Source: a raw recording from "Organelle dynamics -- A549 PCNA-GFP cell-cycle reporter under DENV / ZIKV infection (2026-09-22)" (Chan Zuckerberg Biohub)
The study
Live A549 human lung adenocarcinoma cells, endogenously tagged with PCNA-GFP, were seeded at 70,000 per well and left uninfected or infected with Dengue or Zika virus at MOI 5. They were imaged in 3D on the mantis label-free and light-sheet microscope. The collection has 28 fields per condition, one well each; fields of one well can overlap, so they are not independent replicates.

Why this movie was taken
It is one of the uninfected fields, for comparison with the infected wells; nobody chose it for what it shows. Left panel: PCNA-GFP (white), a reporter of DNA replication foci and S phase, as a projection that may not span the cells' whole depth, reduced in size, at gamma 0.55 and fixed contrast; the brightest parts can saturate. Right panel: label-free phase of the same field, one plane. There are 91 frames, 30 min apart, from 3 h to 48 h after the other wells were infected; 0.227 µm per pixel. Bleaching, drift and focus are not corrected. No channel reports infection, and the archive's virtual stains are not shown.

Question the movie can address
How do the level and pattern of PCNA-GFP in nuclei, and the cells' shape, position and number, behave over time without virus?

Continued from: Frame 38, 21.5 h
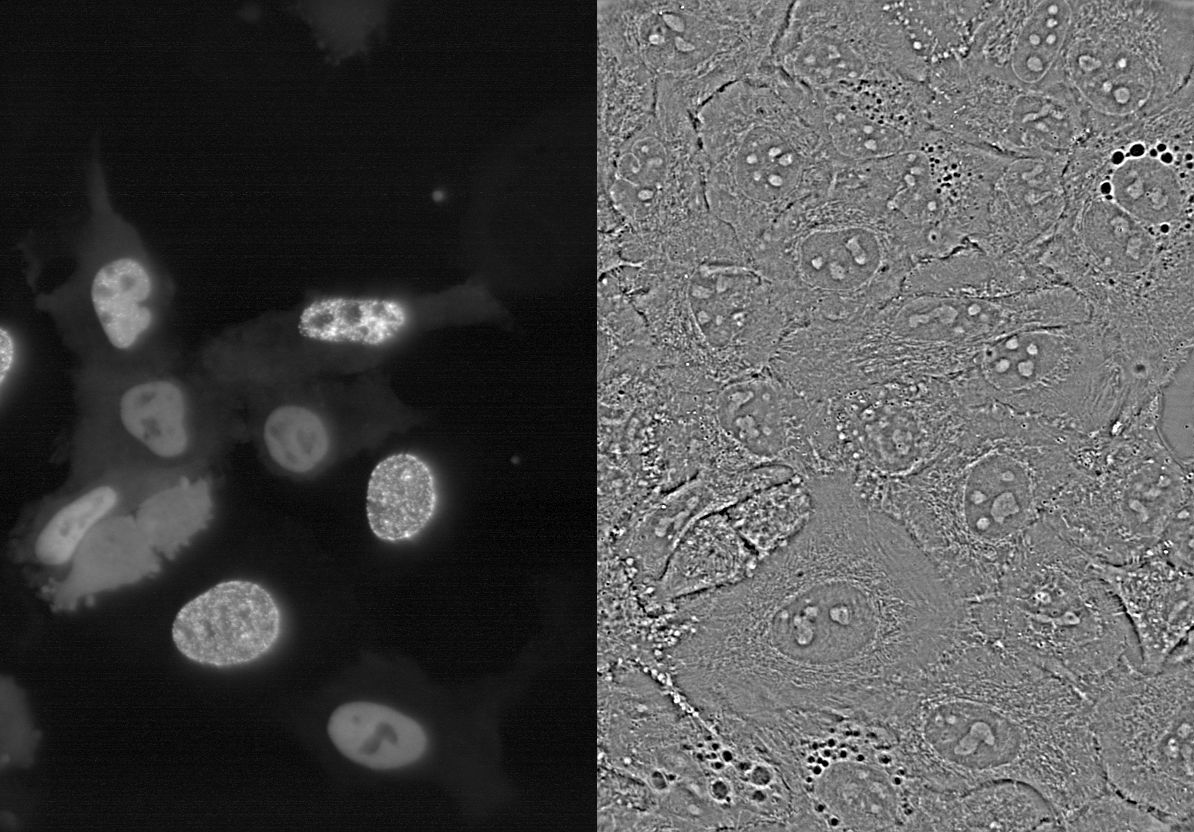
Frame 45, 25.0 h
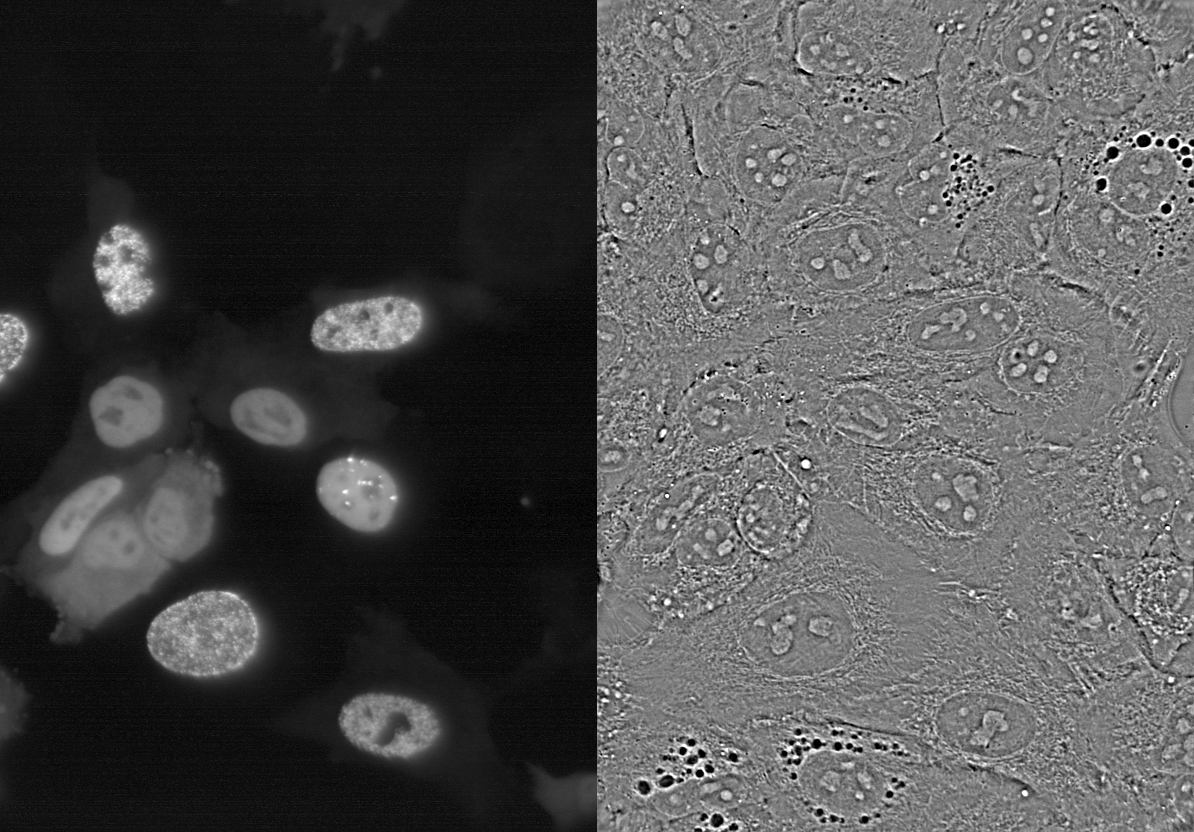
The migrating cell finishes replicating, while the lowest cell begins. In the migrating cell PCNA gathers into coarser clusters by 23.0 h and large, separate ones by 24.0–24.5 h; by 25.0 h the clamp is diffuse with a few points left, probably the last heterochromatic forks. Its S phase has therefore lasted about 14.5 h, and unloading is abrupt after a slow build-up.

The lowest nucleus, diffuse since 3 h, gains a first faint texture at 23.0 h and distinct foci by 23.5 h. It was therefore in a G1 or G1-like pause of at least 20 h, which rules out a lasting arrest. The first daughters continue in S, as do the large and left-edge cells.

The daughters born at 21.0 h rebuild slowly: nuclei are faintly visible by 22.5–23.0 h and clearer by 24.0 h, yet much PCNA remains cytoplasmic at 25.0 h. Their cousins born at 19.0 h concentrated it sooner and stay diffuse, still in G1 after 6 h. The elongated nucleus retains its PCNA throughout.

An untagged cell beside the vacuolated cell loses its nucleoli by 23.5 h, rounds on fibres at 24.0 h and has respread by 24.5–25.0 h, probably after dividing.

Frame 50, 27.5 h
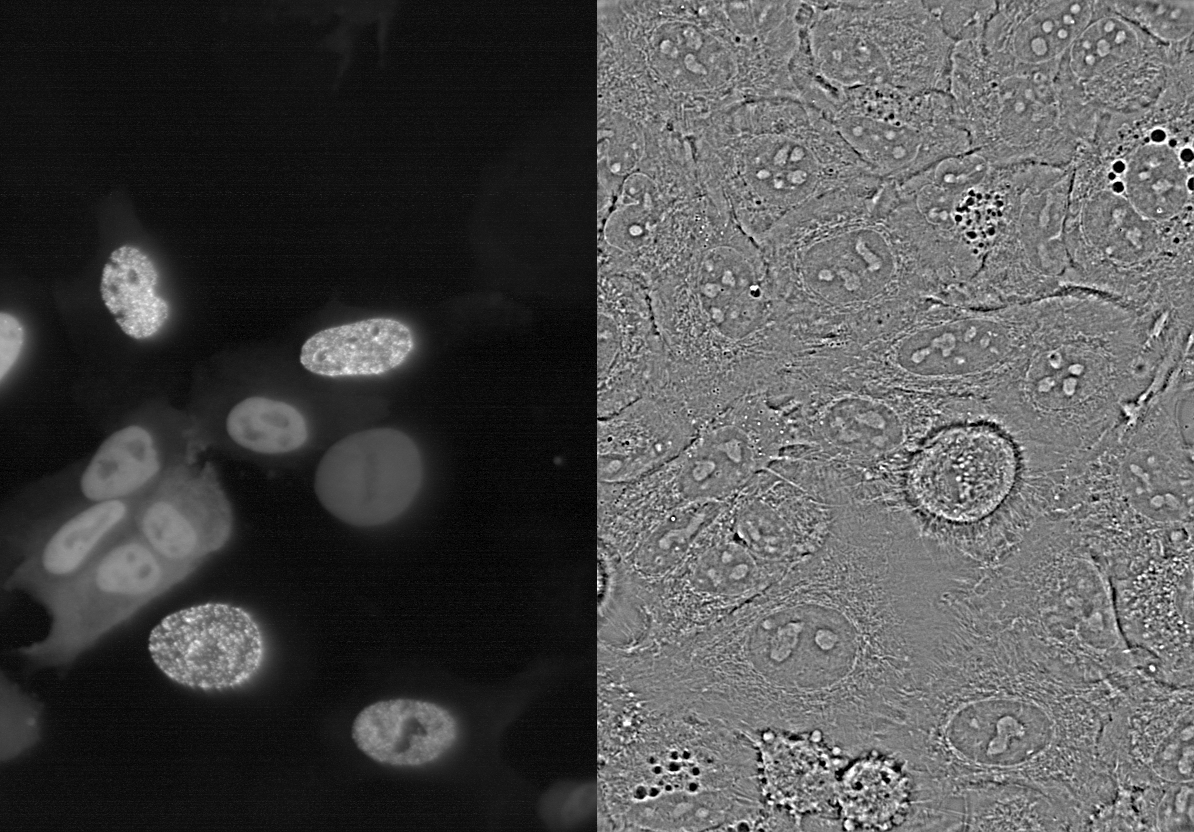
The migrating cell completes G2 and reaches mitosis. Its last foci fade to a few rim points by 25.5 h; its nucleolar voids weaken at 26.5 h and are nearly gone by 27.0 h while PCNA stays nuclear, fitting prophase. By 27.5 h it is round on retraction fibres, with PCNA spread through the cell and reduced along a narrow central band, probably the metaphase plate seen edge-on, since condensed chromosomes exclude most of the unloaded clamp. G2 again took only about 1.5–2 h.

The left-edge nucleus gathers PCNA into bright, coarse foci from 26.0 h and is smooth at 27.5 h, ending an S phase of about 14.5 h. The large cell's foci coarsen too, but it is still replicating after about 18 h.

An untagged cell near the lower edge, packed with dark round inclusions (vacuoles or lipid droplets), rounds by 27.0 h and is a pair by 27.5 h, so its inclusions do not prevent division. The daughters born at 21.0 h now show clear nucleoli and more nuclear PCNA, despite bright cytoplasm; those born at 19.0 h remain in G1.

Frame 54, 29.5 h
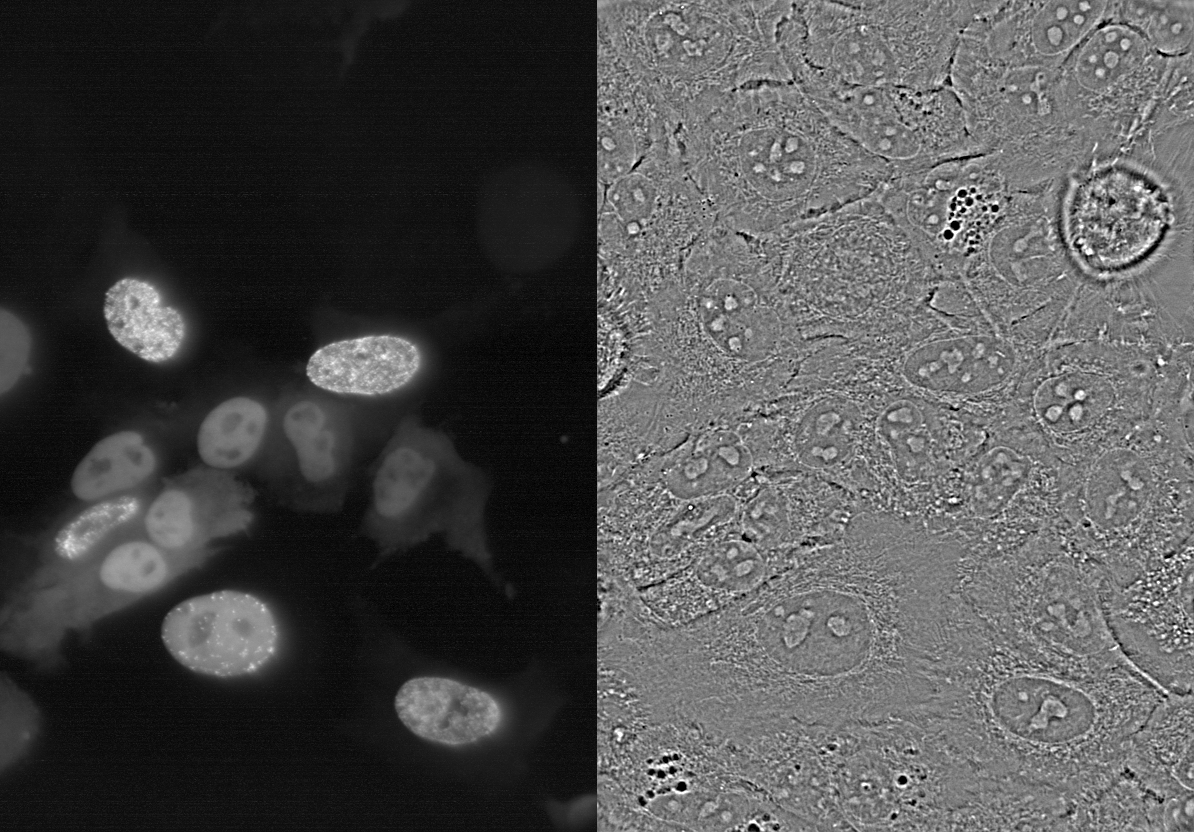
The large cell nears the end of copying its DNA, and the long-diffuse elongated nucleus starts. In the large cell, PCNA gathers into ever larger foci through 29.0 h; by 29.5 h most clamp is diffuse, with small points left mainly at the rim, so S phase has already lasted about 20 h. The elongated nucleus gains bright foci between 29.0 and 29.5 h. It was therefore in G1 or a G1-like pause for at least 26 h, and its fluctuating PCNA retention did not prevent S entry.

The migrating cell is two blebbing daughters by 28.0 h. Their nuclei exceed the cytoplasm in PCNA by 28.5 h, much sooner than in the daughters born at 21.0 h; one is deeply indented.

At the left edge, the cell that ended S by 27.5 h has dimmed and rounded on fibres by 29.5 h, probably entering mitosis after about 2 h of G2. The vacuolated cell present since the start also rounds, its faint signal suggesting weak tagging or autofluorescence. An untagged neighbour loses its nucleoli, probably in prophase.

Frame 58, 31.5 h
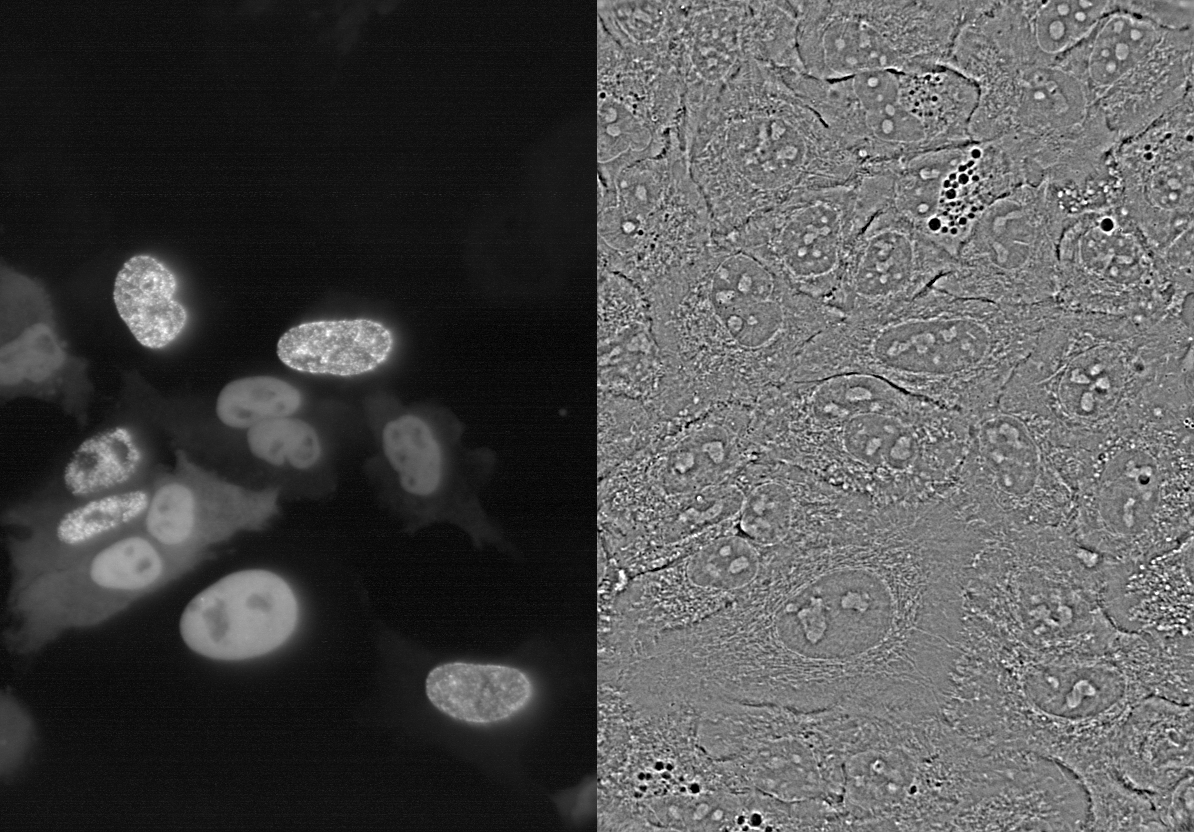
The large cell closes S phase slowly. Its remaining PCNA foci thin from many small rim points to a handful by 30.0–30.5 h, and by 31.5 h the clamp is almost uniformly diffuse around intact nucleoli. The last forks therefore took about 2 h to finish, bringing its S phase to roughly 22 h.

Another G1 cell, one of the daughters born at 19.0 h, starts replicating: faint foci texture its nucleus at 30.5 h and are distinct by 31.0 h, putting its G1 near 11.5 h. Its sister stays diffuse, as do the daughters born at 21.0 h.

The left-edge cell's mitosis is supported: it blebs at 30.0 h and respreads, with a PCNA-rich nucleus by 31.0 h; a sister may lie outside the field. The untagged prophase cell rounds at 30.0 h and leaves two nuclei by 31.5 h. Two further untagged cells, at the upper and lower margins of the field, retract at 30.5 h and respread by 31.0–31.5 h, probably also dividing. The vacuolated cell blebs, then respreads, apparently as two cells sharing its inclusions.

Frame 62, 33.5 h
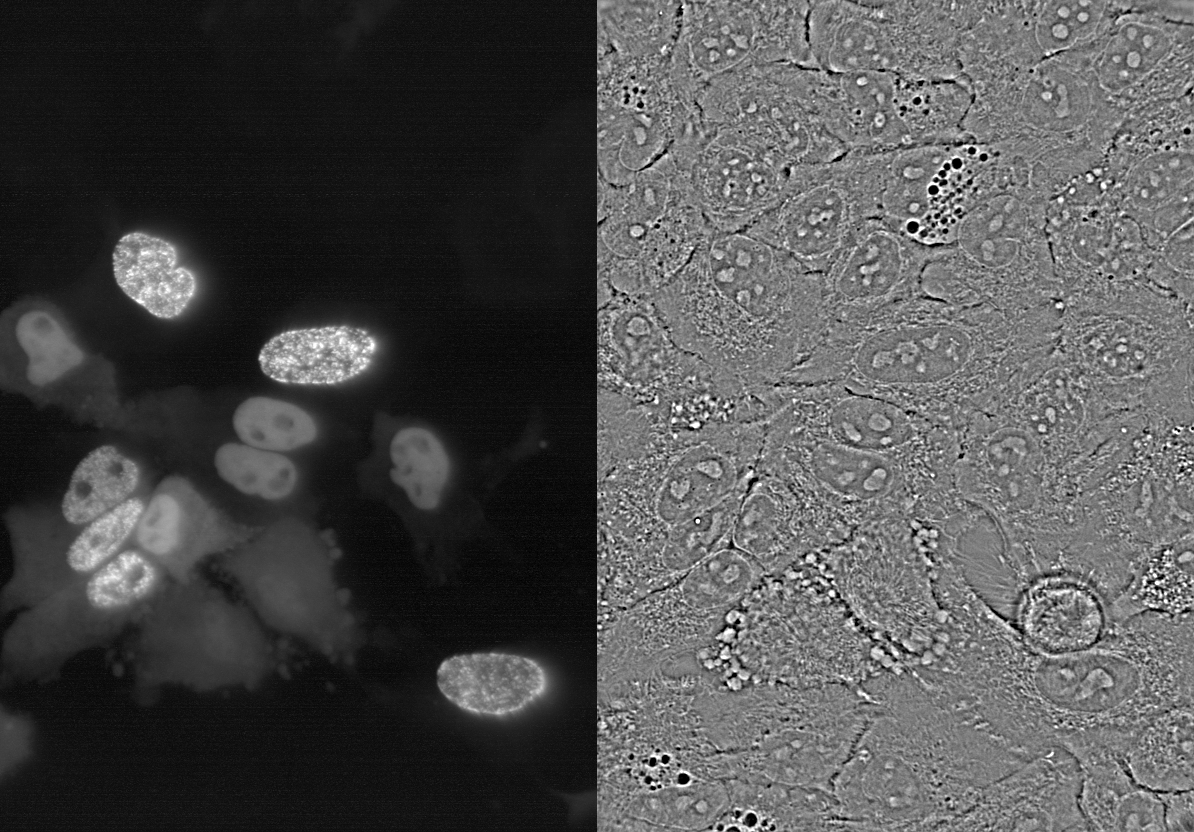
The large cell passes from its slow S phase to division in a rush. Its last PCNA points have nearly gone at 32.0 h; at 32.5 h the cell is retracting and its nucleoli are fading while PCNA stays nuclear, fitting prophase. By 33.0 h it is round on long retraction fibres, with PCNA spread throughout except for a narrow band, probably the metaphase plate. By 33.5 h it is two large, blebbing daughters without PCNA-rich nuclei. G2 lasted about 1 h after roughly 22 h of S.

The lower of the two daughters born at 21.0 h, in PCNA-rich cytoplasm, gains foci between 32.5 and 33.0 h, giving a G1 near 12 h. Its slow PCNA reimport therefore did not block S entry; its sister stays diffuse. The first daughters remain in S after 12–13 h, with somewhat coarser foci.

Among untagged cells, an upper one rounds at 32.0 h, splits and respreads by 33.0 h. A second, nearer the sheet's right margin, retracts at 32.5 h with a band of chromosomes across it and leaves two nuclei by 33.5 h. Another rounds beside the lowest replicating cell from 33.0 h but has not divided.

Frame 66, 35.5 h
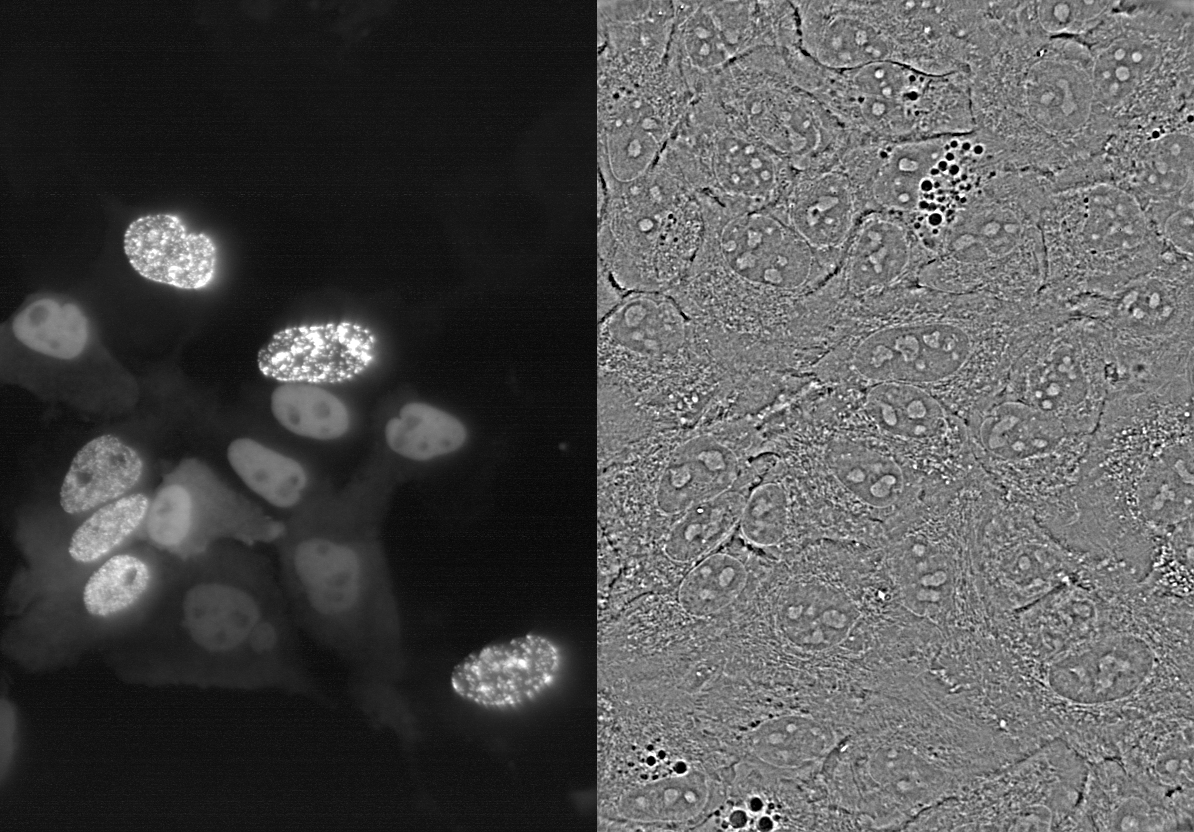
The large cell's daughters rebuild their interphase nuclei quickly. Faint PCNA-rich nuclei appear by 34.0 h as blebbing subsides and the cells flatten, and nucleoli are clear by 34.5–35.0 h, although much clamp is still cytoplasmic. One daughter carries a small round PCNA-containing body against its main nucleus from the first sight of that nucleus at 34.0 h. This is probably a micronucleus, perhaps from a lagging chromosome after the 22 h S phase and rushed G2, although a nuclear lobe would look similar. In other cells most micronuclei likewise appear directly after mitosis (PMC2851613).

The first daughters approach the end of S in the order they entered it. The smooth-sided one, about 15 h in, now has large, separate foci inside and along its rim; its indented sister, about 14 h in, is less advanced. The lowest cell shows the same coarsening after only about 12 h.

The rounded untagged cell divides by 34.0 h and leaves two respread nuclei. The diffuse-PCNA pair separates as the indented cell migrates towards it; all three still lack foci.

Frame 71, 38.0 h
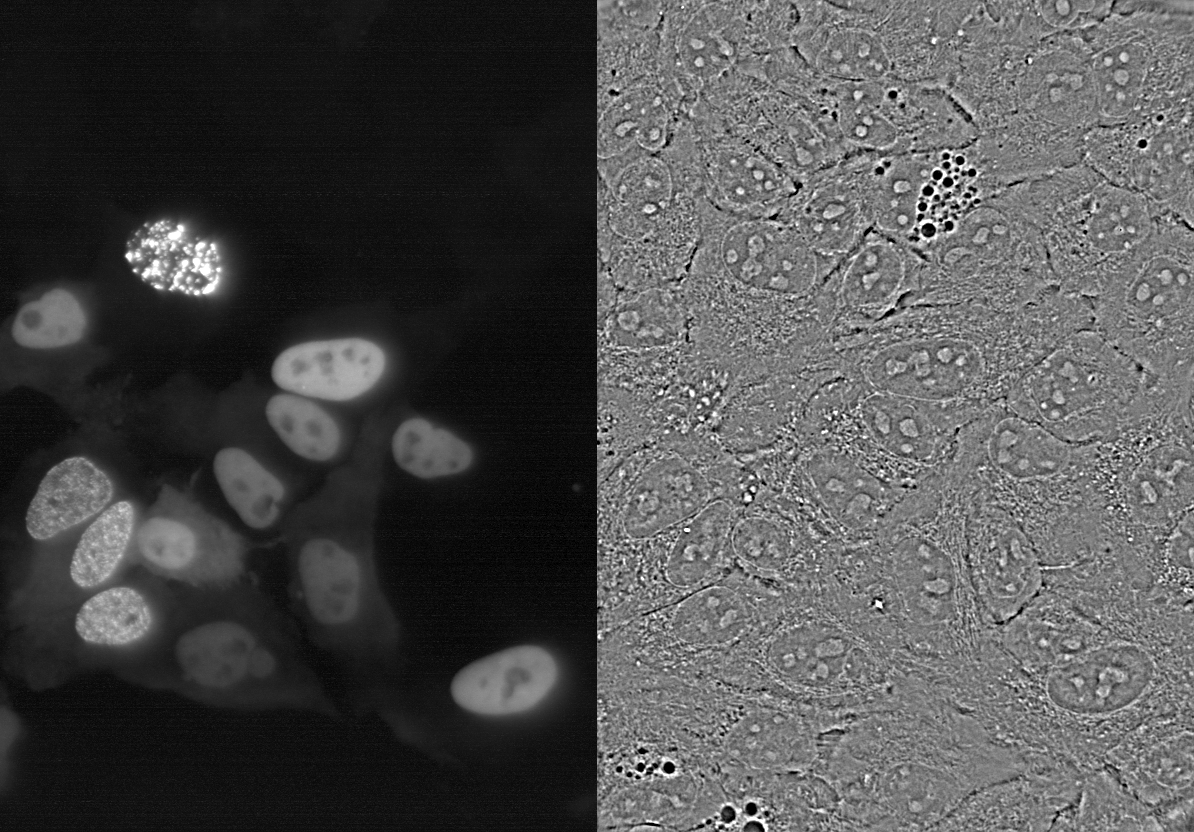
Two cells finish replicating, and not in the order they began. The lowest cell, which entered S at about 23 h, has only scattered large PCNA foci on a diffuse background by 36.5 h and is almost smooth by 37.0 h, so its S phase took about 14 h. The smooth-sided first daughter still holds large, dense foci at 36.5 h, but by 37.0 h most clamp is diffuse, with points mainly at the rim, and these are nearly gone by 37.5 h: about 17 h of S. Both nuclei become brightly diffuse as released PCNA refills the nucleoplasm. Their nucleoli are intact at 38.0 h, so they are probably in G2, not prophase.

The indented sister entered S only about an hour later and now reaches the coarse, separate late-S pattern.

The three clustered replicating nuclei keep fine foci. Their PCNA-rich neighbour, born at 21.0 h, remains diffuse after 17 h, well beyond its sister's 12 h G1. The probable micronucleus persists and retains PCNA. No division is clear.

